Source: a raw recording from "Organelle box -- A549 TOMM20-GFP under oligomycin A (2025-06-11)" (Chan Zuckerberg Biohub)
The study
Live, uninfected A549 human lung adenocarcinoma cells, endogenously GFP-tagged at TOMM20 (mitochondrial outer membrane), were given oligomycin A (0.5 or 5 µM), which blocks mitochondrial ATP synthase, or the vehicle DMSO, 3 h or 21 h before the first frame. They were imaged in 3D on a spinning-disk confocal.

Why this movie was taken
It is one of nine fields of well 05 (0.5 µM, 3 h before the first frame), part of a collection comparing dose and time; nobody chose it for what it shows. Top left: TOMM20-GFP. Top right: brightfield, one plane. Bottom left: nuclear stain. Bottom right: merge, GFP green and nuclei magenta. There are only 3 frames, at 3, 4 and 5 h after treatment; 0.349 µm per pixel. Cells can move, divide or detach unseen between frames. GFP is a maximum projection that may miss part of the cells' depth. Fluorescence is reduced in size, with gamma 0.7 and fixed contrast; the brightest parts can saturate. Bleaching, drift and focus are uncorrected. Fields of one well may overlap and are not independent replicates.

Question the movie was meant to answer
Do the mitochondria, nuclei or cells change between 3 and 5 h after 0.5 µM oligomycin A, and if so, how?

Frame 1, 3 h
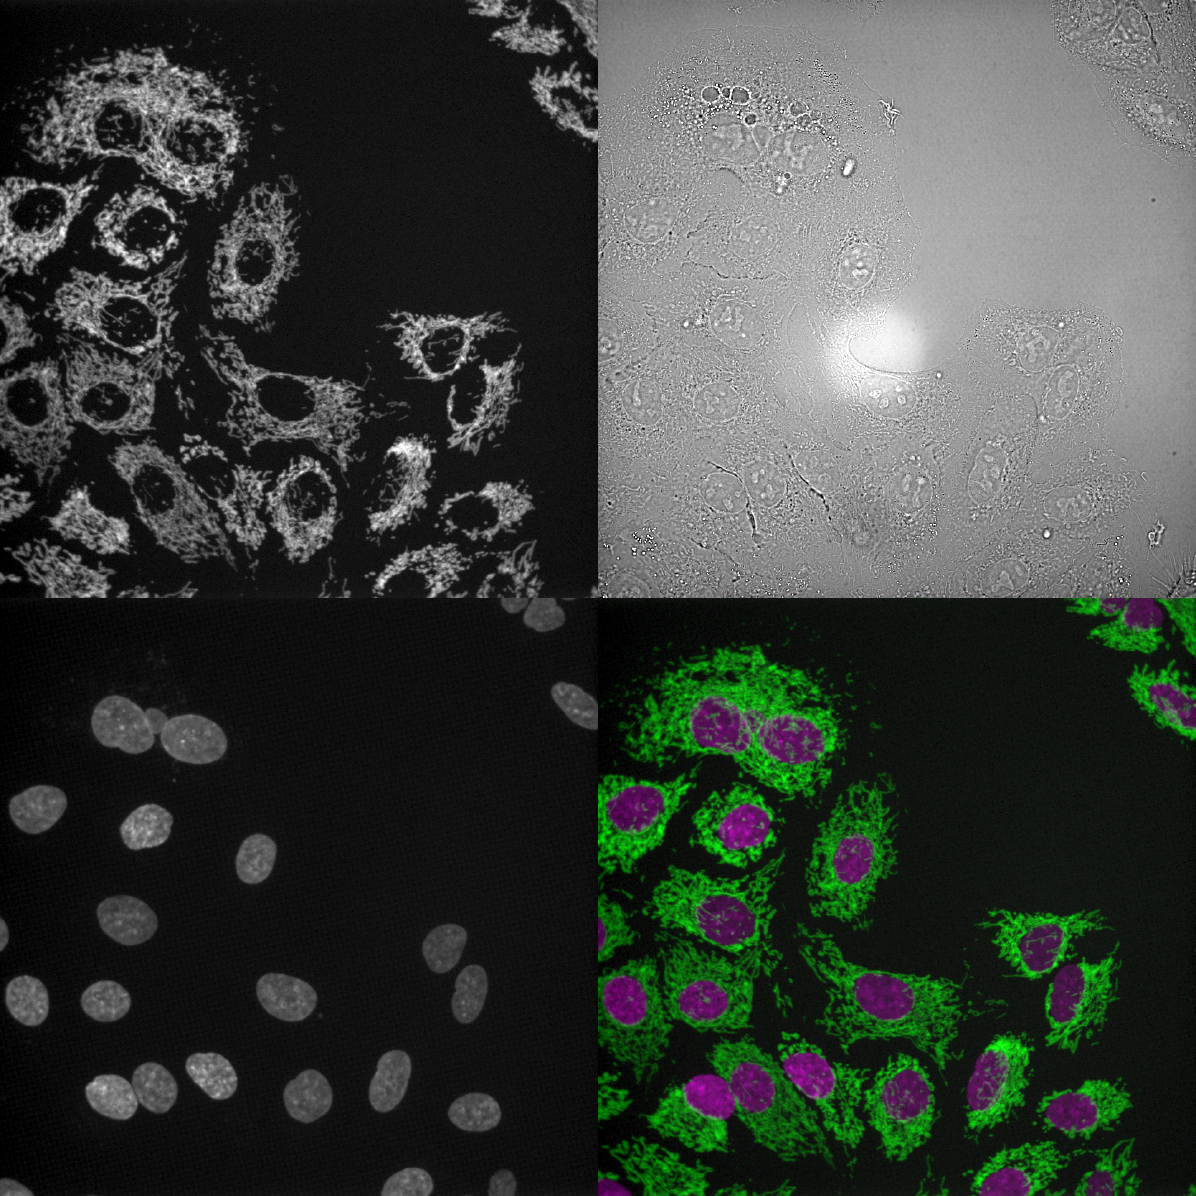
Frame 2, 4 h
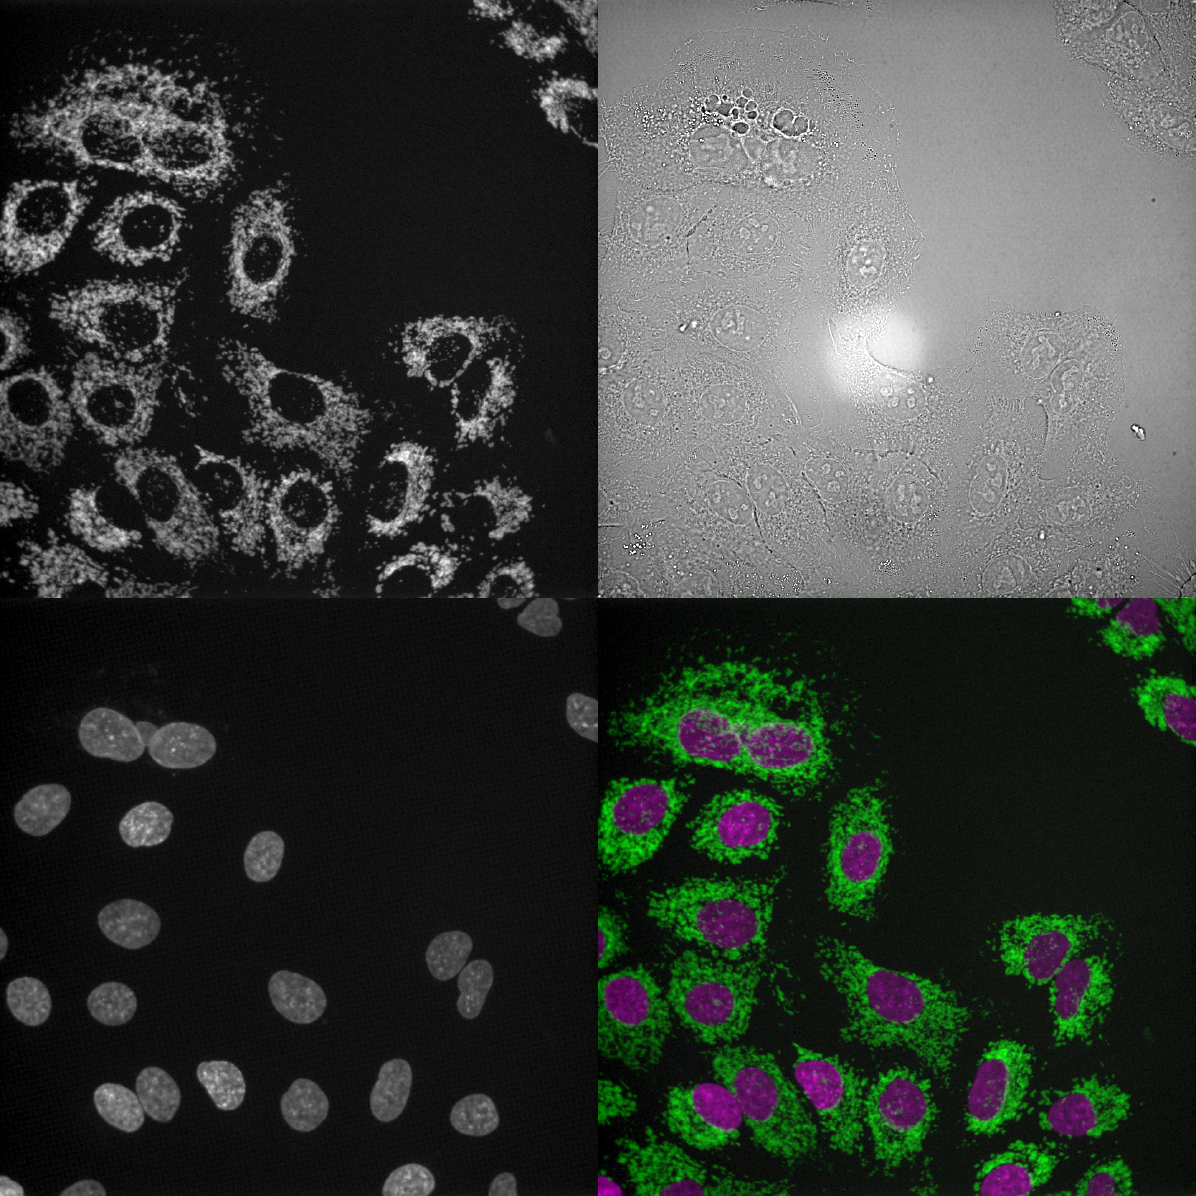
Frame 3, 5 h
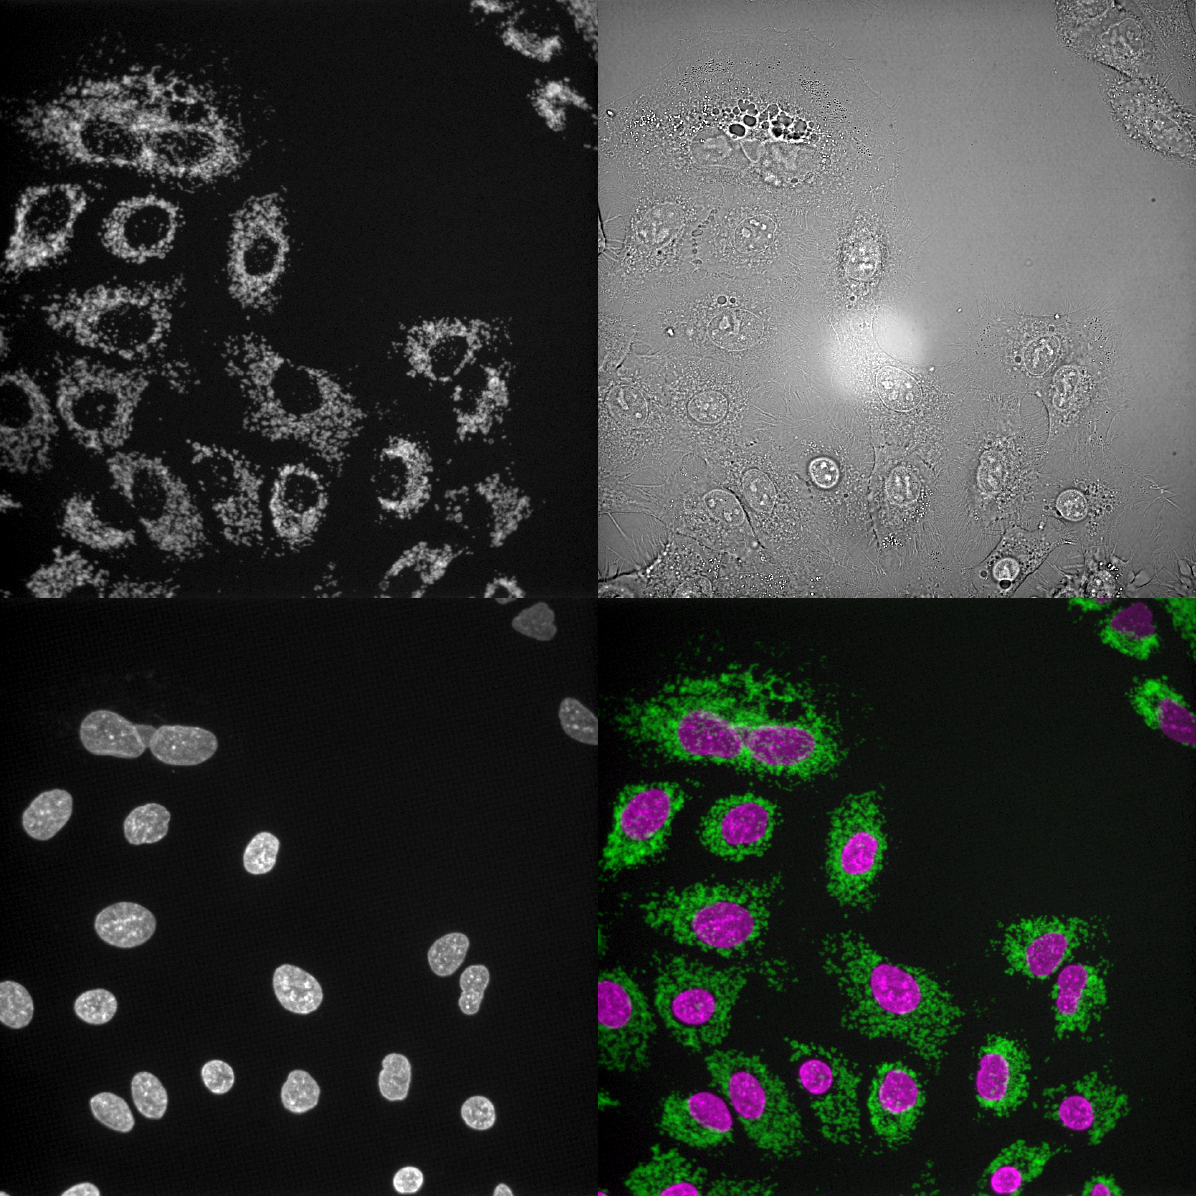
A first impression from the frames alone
Corner-island cells lose their networks but escape the nuclear response. Seen: at 5 h the two corner nuclei stay about as dim as at 4 h and are not visibly rounded, although one lies partly outside the field. Nearly every other nucleus in the field brightens. The corner cells also look flat and intact in brightfield, yet their TOMM20-marked mitochondria are short and clumped like those elsewhere. Both groups share well, drug and medium, so drug time alone does not explain the difference. Inference: mitochondrial fragmentation and nuclear injury are separable steps, and the second may need a higher local dose. One possible cause is light. These cells may receive less at the field edge, or lie on an outer side of the nine-field grid where no neighbouring field adds exposure. Different dye load or island density are alternatives.

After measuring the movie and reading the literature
Some cells' nuclei escape brightening, untreated ones too
Two cells at the picture's corner change their mitochondria without the nuclear brightening seen in 15 of 16 fully visible nuclei elsewhere, but 8 of 42 nuclei in a drug-free control are spared too, so this looks like uneven stress or dye signal, cause untested, rather than a special effect of oligomycin.

The cause is untested: no unilluminated well, stage coordinates or dye-efflux readout was available. What is seen is this. In the main field the two measurable nuclei of the upper-right island rise only 1.06- and 1.10-fold in mean stain between 4 and 5 h, while 15 of 16 whole nuclei elsewhere rise more than 1.3-fold (median 2.41) and shrink to 0.80 of their area. They are the two lowest of 20, picked after the fact. They did not start unusually dim, and fixed shading cannot explain a ratio over time. Clipping makes their area unreliable. Their mitochondria change from tubules to short clumped pieces, mainly by eye, though a maximum projection could exaggerate clumping, and the cells stay flat.

What it means is more ordinary. In the one DMSO movie opened, 17 of 30 whole nuclei also brighten, median area falls to 0.86, and mitochondria shorten. So the nuclear response does not require oligomycin, though oligomycin may alter it. Sparing is not a corner property: 16 of 26 nuclei in another field of the same well neither brighten nor shrink, and 8 of 42 in DMSO. In the DMSO corner a dim nucleus touches one that brightens. The response is clustered in 4 of 6 movies, but not significantly in the main one.

Brightening and shrinking can part. In two fields 24 of 40 nuclei brighten between 3 and 4 h with little area change, but in the other four movies only 2 of 82 do, and at 5 uM nuclei shrink without brightening. Extra dye is an inference: depth and focus effects are not excluded. A549 cells are known to vary in Hoechst efflux.

The light hypothesis is open. Fields overlap. Under one grid handedness, exposure count tracks brightening in the main movie (rho 0.66) and shrinkage in DMSO (rho -0.54), pooled p 0.02-0.07, uncorrected for two handednesses. Against it, the other handedness gives nothing, the right one could not be fixed, one field runs the opposite way (rho -0.49), and DMSO brightness is unrelated. Coherence also fell more in spared cells (rho 0.27), which does not fit a simple mild-stress order.

The record has no paper and none was found. The nearest opened paper is PMC5113006 on A549 dye efflux; light damage and light-altered mitochondria are also known. What is left is this particular co-occurrence. Its main use is a warning: changes between 3 and 5 h should not be credited to oligomycin without matched DMSO and unilluminated controls.

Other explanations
1. Fewer light exposures at the corner. About 0.35 as a contributor, 0.1 as the whole cause. The decisive test, stage coordinates, could not be run. For: 000001 and 000000 overlap (dy -302, dx +243 px, NCC 0.83-0.97), about 29% of the frame area. Assuming a regular 3x3 grid, the corner is exposed once per time point in either handedness. With one handedness, exposure count tracks brightening in the main movie (rho 0.66, p 0.002) and shrinkage in the main movie (-0.53, p 0.016) and DMSO (-0.54, p<0.001); pooled against wrong-grid nulls p 0.024-0.042 for area, 0.059-0.069 for brightness, uncorrected for two handednesses. Against: the other handedness gives nothing (p 0.36-0.90); handedness was not fixed because the predicted strip with 001002 did not register; 001002 goes the opposite way (rho -0.49, p 0.012); DMSO brightness is unrelated (0.15, p 0.34), with single-exposure nuclei at x2.25; in 000001 neither measure is significant (p>=0.1).
2. Cell-to-cell difference in dye influx/efflux or membrane state. About 0.4 as a contributor, untested. For: mean x area rises (main median x1.72), and A549 is heterogeneous in ABCG2 efflux (PMC5113006). Against: depth effects are not excluded, dye identity is not stated, no transporter readout.
3. Higher local oligomycin dose needed for the nuclear step. About 0.05. Against: the response in DMSO; at 5 uM brightness x0.99 with area 0.66.
4. Vignetting, clipping, dye load or focus alone. About 0.07. Against: time ratios, matched nuclei, start intensities; focus is not separately testable.
5. Crowding. No relation in the main movie (rho 0.002); borderline in 000000 (rho -0.44, p 0.051).

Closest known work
Nearest, PMC5113006 (opened, passages): same A549 line, Hoechst 33342, cell-to-cell ABCG2 efflux variation sets nuclear staining. Differs: flow cytometry, no oligomycin, imaging or mitochondria. Left as new: only the co-occurrence, in live A549 cells, of altered mitochondria with unchanged nuclear stain, mechanism unknown.
PMC4611486 (opened, passages): light damage is strongest at 405 nm and differs between cell lines. Differs: single-molecule intensities, no nuclear stain rise in the passages read.
PMC11468280 (opened, passages): Hoechst live imaging tolerated at very low dye at 4x; phototoxicity not excluded at higher magnification. No per-nucleus stain rise in the passages read.
PMC11853634 (opened, passages): mitochondrial shape change caused by laser exposure. Differs: pearl-necklace form, fibroblast-specific, red dyes.
PMC11567556, PMC12913851, PMC10329692 (openings only, not opened): phototoxicity in organoids; Hoechst tracking of chromatin after micro-irradiation; nuclear condensation with mitochondrial fragmentation in stressed neurons.

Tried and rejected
Vignetting: rejected with matched nuclei in overlapping fields. Low starting stain: rejected. Density: see rivals. Distance from field centre: weak negative trends in three well-05 fields including the main one (rho -0.39 to -0.45, p 0.016-0.059), absent in 000000 and DMSO; a contribution is not excluded. Registration of the main field or 001002 to others: no convincing match. Brightfield registration fails even on the known pair, so its negative carries no weight. Coherence: unreliable, ratio about 1.0 in responders of 000001 and 000000 although networks visibly change. Skeleton length also misbehaves: it rises at 5 uM (64.5 to 79.3), where mitochondria are already punctate at 3 h. Some DMSO, 000001 and 5 uM links are wrong or merged (area ratios 0.19 and 2.37); medians are used for that reason. Two further folders (other6, other9) were present in /data; I did not open them, keeping to the five-movie limit.

